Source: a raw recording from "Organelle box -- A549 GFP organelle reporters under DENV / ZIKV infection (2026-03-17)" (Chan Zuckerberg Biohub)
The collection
Live A549 human lung adenocarcinoma cells, each well carrying one GFP-tagged organelle marker, were imaged in 3D every 6 h on a spinning-disk confocal in two uninfected control wells, one Dengue-infected well and one Zika-infected well. It surveys organelles and cell form during infection. This field was not chosen for what it shows and may be uneventful.
This movie: one field of the Dengue well, C1 (9 fields filmed with this marker; fields may overlap and are not independent replicates). Left: GFP-tagged NPM1, a nucleolus marker, as a maximum projection that may not span the cells' whole depth, reduced in size, gamma 0.7; the brightest parts can saturate. Right: label-free phase reconstructed from brightfield, one plane. No channel reports which cells are infected. Five frames, at 0, 6, 12, 18 and 24 h after the first; filming began a few hours after virus was added, exact delay and dose not given. 0.353 µm per pixel; contrast is fixed across the set. No correction for bleaching, drift or focus. Cells can move, divide or detach unseen between frames.

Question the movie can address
Over 24 h in a Dengue-exposed well, do the NPM1 signal, the nuclei, or the number and shape of the cells change, and how does this compare with uninfected and Zika wells?

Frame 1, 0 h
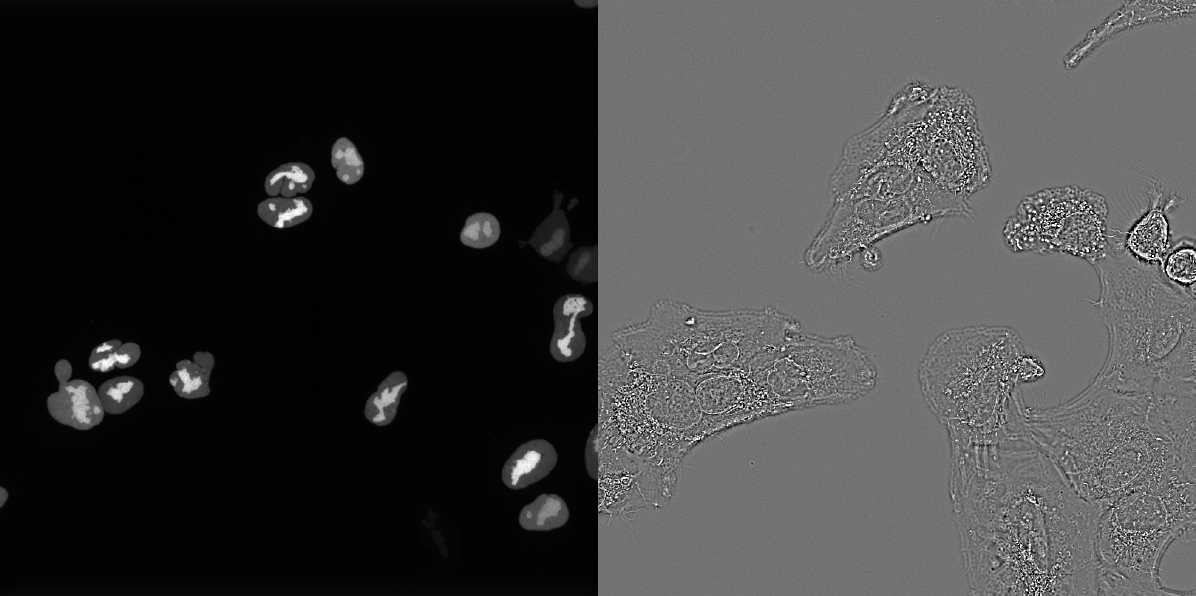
These A549 lung cancer cells make ribosomes in their nucleoli, where GFP-NPM1 marks the granular component, the outer layer in which pre-ribosomal subunits mature. NPM1 condenses there with rRNA and ribosomal proteins and exchanges with a nucleoplasmic pool, so its distribution is a sensitive readout of nucleolar stress. Dengue replicates on ER membranes, but its capsid protein is known to enter nuclei and nucleoli, so the experiment asks whether exposure disturbs this compartment, the nuclei or the cells.

Most cells are now in interphase with assembled nucleoli, many fused into large, irregular or branching bodies, as expected of growing tumour cells. Several nuclei are lobed, cleft or budded; A549 nuclei are often irregular, so this need not reflect infection. A few, including the round nucleus of a compact, granular cell, hold more NPM1 in the nucleoplasm relative to the nucleolus, perhaps reflecting recent division, expression level or mild stress.

Near one edge, two adjacent rounded, refractile cells have dim NPM1 throughout the cell body and a brighter bar inside each. This fits mitosis, when nucleoli dissolve and some NPM1 coats the chromosomes; they may be separating sisters, though dying cells remain possible. The other cells are spread and attached in small islands, with no clear virus-induced damage.

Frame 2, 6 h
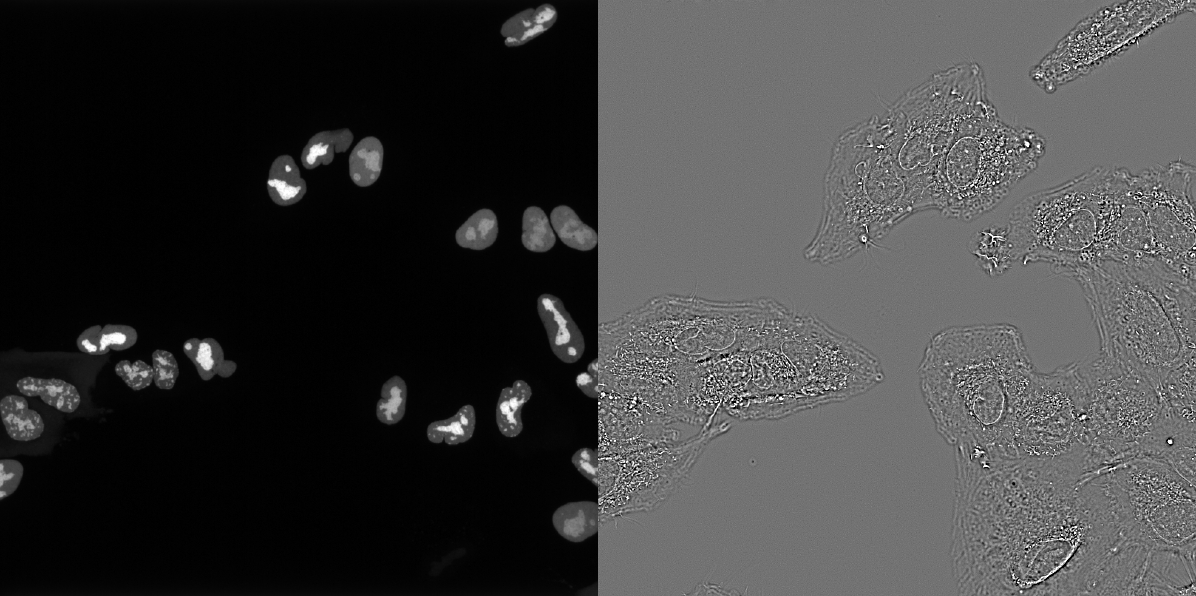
The cells have kept cycling through these 6 h, and the rounded pair seen earlier now looks mitotic rather than dying: two spread cells with adjacent interphase nuclei occupy that spot, with NPM1 back in irregular nucleoli. Because there are two nuclei rather than four, the pair was probably already separating sisters.

Other divisions probably occurred unseen. Where a nucleus with one large nucleolus lay, two neighbouring nuclei now carry larger nucleoli plus many small NPM1 foci. Two more pairs in the opposite island are strongly speckled, and the pair at its edge lies in faint cytoplasmic NPM1. After mitosis, NPM1 is known to re-enter nuclei and gather in prenucleolar bodies, which feed the reforming nucleoli, so these pairs are probably at different points in early G1. Nucleolar stress could also scatter NPM1, but the pairing favours division.

Long-standing interphase nuclei keep compact nucleoli, and the islands remain attached, so there is still no clear Dengue effect.

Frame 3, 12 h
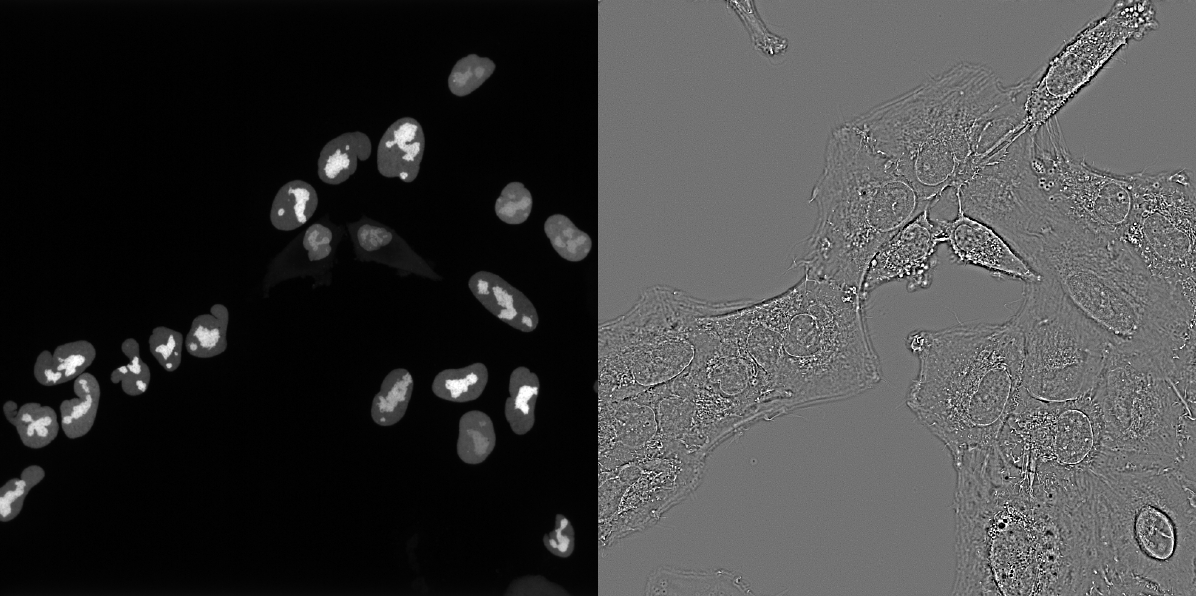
The cells completed another division during this interval, and the earlier newborn nuclei rebuilt their nucleoli. Between the islands, two small, tapered cells still joined by a narrow neck hold faint cytoplasmic NPM1, with small nuclei whose nucleoli are dim and branching or patchy. They are probably sisters in early G1, re-importing NPM1 after mitosis. Their parent was probably one of the nearby nuclei with a high nucleoplasmic signal, but the 6 h gap hides which one.

The speckled nuclei in both islands have lost nearly all their small foci and now carry consolidated nucleoli, and the cytoplasmic NPM1 at the far edge has cleared. That reversal supports prenucleolar bodies and argues against sustained nucleolar stress. Some of these nuclei have also grown, as expected in G1.

The islands spread and now meet around the new pair. Budded nuclei persist, and one NPM1-poor cell, whose weak signal still sits in a nucleolus, is granular and now has vacuoles ringing its nucleus. Neither feature is specific to infection, and no general Dengue effect is evident.

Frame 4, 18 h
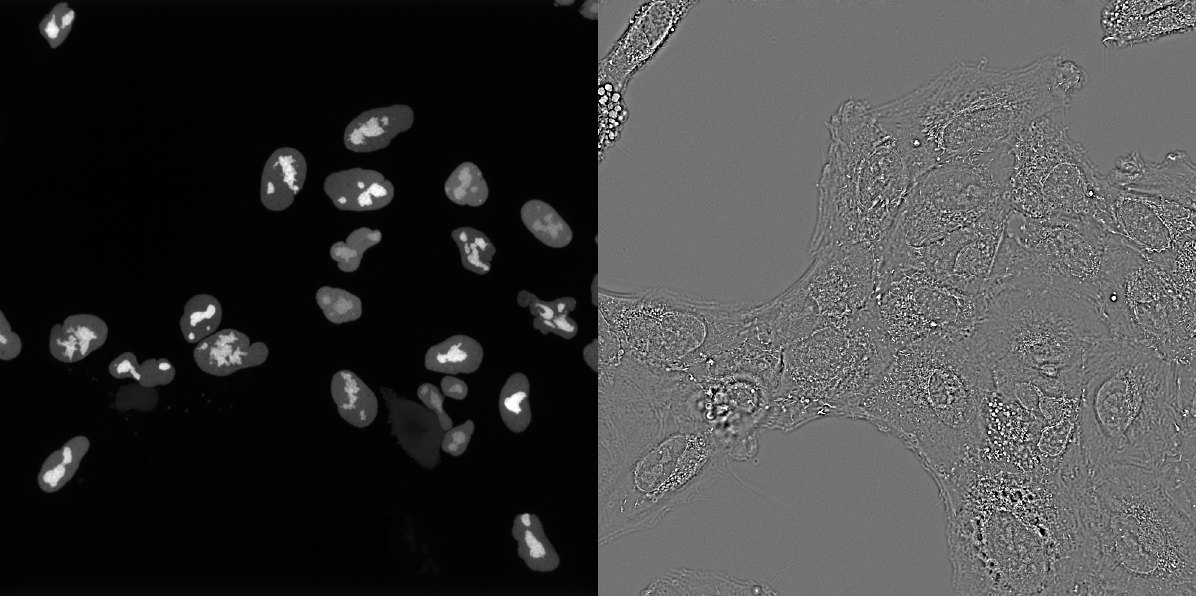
The sister cells born before 12 h have moved into G1: they have spread into the gap, faint NPM1 has cleared from their cytoplasm and both nuclei have grown, one with two lobes. Their spreading helps join the islands into one sheet.

One neighbour looks abnormal. Where a single nucleus rich in nucleoplasmic NPM1 lay, there are now three small nuclear bodies, one drawn out into a narrow neck, each with a nucleolus. Beside them lies a sharply bounded, vesicle-rich cell body with no clear nucleus, as bright in NPM1 as the mitotic cells at 0 h and about twice as bright as the newborn sisters' cytoplasm at 12 h. A faulty mitosis probably explains both: the three nuclei re-imported NPM1, while a division product without a working nucleus could not. Nuclear fragmentation with leakage is also possible. Two misshapen nuclei now flank the site of an elongated one and may be its daughters.

In the opposite island, a rounded, blebbed cell with faint NPM1 and scattered specks is probably dying, and the NPM1-poor cell's vacuoles are more crowded around its nucleus. Dengue could contribute, but tumour cells also missegregate and die uninfected. Most nucleoli remain intact, so no field-wide NPM1 release is evident.

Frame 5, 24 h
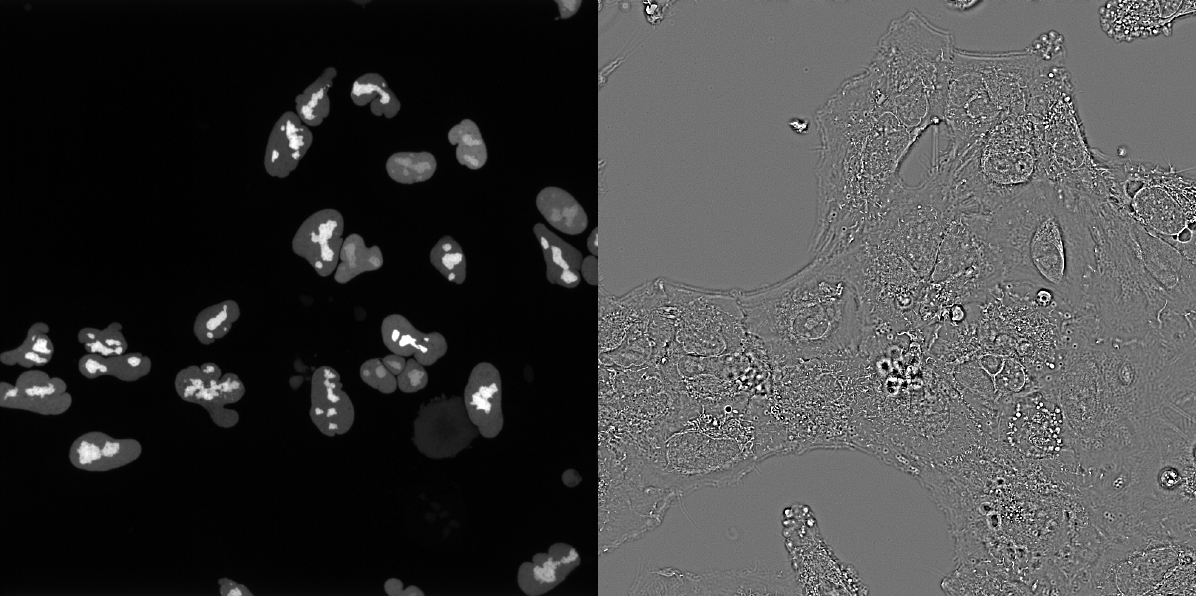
Most cells keep concentrating NPM1 in their nucleoli, so 24 h of filming shows no field-wide nucleolar breakdown. Nuclear shape has changed more: several nuclei are now deeply cleft, curved or dumbbell-shaped, including the once-oval one above the three small nuclear bodies. Crowding, cytoskeletal forces or infection could bend them; A549 irregularity alone remains possible.

The three bodies have rounded and packed together without the narrow neck, each keeping a nucleolus. This favours functioning nuclei from a faulty mitosis over ongoing fragmentation. Beside them, the faint NPM1 fills a rounded, vesicle-rich body with no evident nucleus, perhaps a dying cell or a division product without one.

Between the former islands, a refractile cluster holds faint NPM1 fragments, probably apoptotic remains. A second granular cluster without visible NPM1 lies close to the earlier blebbed cell's site and may be its residue. The NPM1-poor cell keeps some vacuoles, and its nucleolus, one elongated body up to 6 h, is now several small pieces in a broad nucleus. Its nucleolus may be remodelling under stress or with growth, but this is one dim cell. Death stays local and the sheet persists. An uninfected cell in this experiment also formed several small, nucleolated nuclei after an apparent mitosis, so that outcome does not require Dengue.

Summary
A549 cells mature ribosomal subunits in nucleoli, where NPM1 condenses in the granular component and exchanges with a nucleoplasmic pool. Mitosis dissolves this compartment, and each daughter must re-import NPM1 and rebuild it. At 0 h most cells were in interphase, while a rounded pair held dispersed NPM1. By 6 h that pair had probably become two interphase cells, and speckled nuclear pairs elsewhere fitted early G1. By 12 h those nuclei had consolidated their nucleoli, and new sisters had appeared with faint cytoplasmic NPM1. By 18 h these sisters had spread and cleared it, helping the islands join into a sheet. At 18 h one neighbour had three small nuclear bodies beside an NPM1-filled body with no clear nucleus, probably from faulty mitosis, and a blebbed cell was probably dying. By 24 h the three bodies were compact and still held nucleoli, probable apoptotic remains lay between the former islands, and several nuclei were deeply cleft or curved. Nucleoli persisted across the sheet.

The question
NPM1 shows no field-wide loss or release here: the 6 h speckling resolves by 12 h, as expected after division. The median nucleolar-to-nucleoplasmic NPM1 ratio was about 5 at 0 h and 6.5 at 24 h; at 24 h three uninfected fields, one Zika field and a second Dengue field gave about 5 to 7. Visible nuclei rise from roughly 17 to the high twenties, through probable divisions and some cell movement, and they also rise in the controls (about 17 to 24–32) and in Zika (about 22 to 45). Deeply lobed outlines, including some touching nuclei, rise from under a tenth to about a third in both Dengue fields. In controls they are 8–17% at 24 h, although one control field reached about a third at 12 h; in Zika they reach about half at 18 h. The Zika field also shows more fragmented nuclei and rounded dying cells. With few nuclei, one Dengue and one Zika well, and different crowding, this suggests but does not establish an effect on nuclear shape. In other work Dengue capsid lowered nucleolar NPM1 in neurons, whereas the related Zika capsid did not do so in proliferating cells [PMC5709411], so preserved nucleoli here do not exclude infection. Infected cells are unmarked, so cell-specific effects could be missed.

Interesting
1. The three-bodied cell (18 and 24 h) keeps a nucleolus in each body, suggesting that each holds chromosomes with active ribosomal genes. An uninfected cell did much the same: an apparently mitotic cell beside a blebbed, NPM1-filled body at 6 h was replaced by a cluster of small nucleolated nuclei at 12 h. Multipolar mitosis or failed cytokinesis could explain both without virus; confidence is moderate. Filming every few minutes with labelled histone, plus rDNA FISH, would test it, with viral staining to check infection.

2. A high nucleoplasmic-to-nucleolar NPM1 ratio seems to run in families. Nuclei fall into two groups, with nucleolar signal about 2–3 or 5–8 times the nucleoplasm. The cells that the 0 h pair became are in the low group at 6 and 12 h, the 12 h sisters stay there at 18 h, and the three-bodied cell matches its probable parent. Two of three uninfected fields also contain clear low-ratio nuclei at 0 and 24 h, so infection is not needed. Inherited reporter expression or ribosome-making activity could cause this; confidence is moderate for the groups and low for inheritance, because lineages are inferred. Continuous tracking, endogenous NPM1 staining and nascent rRNA labelling would separate these.

3. The NPM1-poor cell has perinuclear vacuoles by 12 h, most crowded at 18 h and still present at 24 h, while its single elongated nucleolus becomes several small pieces. The vacuoles could be swollen endosomes or ER, and the nucleolar change stress or nuclear growth; confidence is low, since this is one dim cell and one focal plane can mislead. Organelle markers with viral NS3 or dsRNA staining would identify them and any link to Dengue.

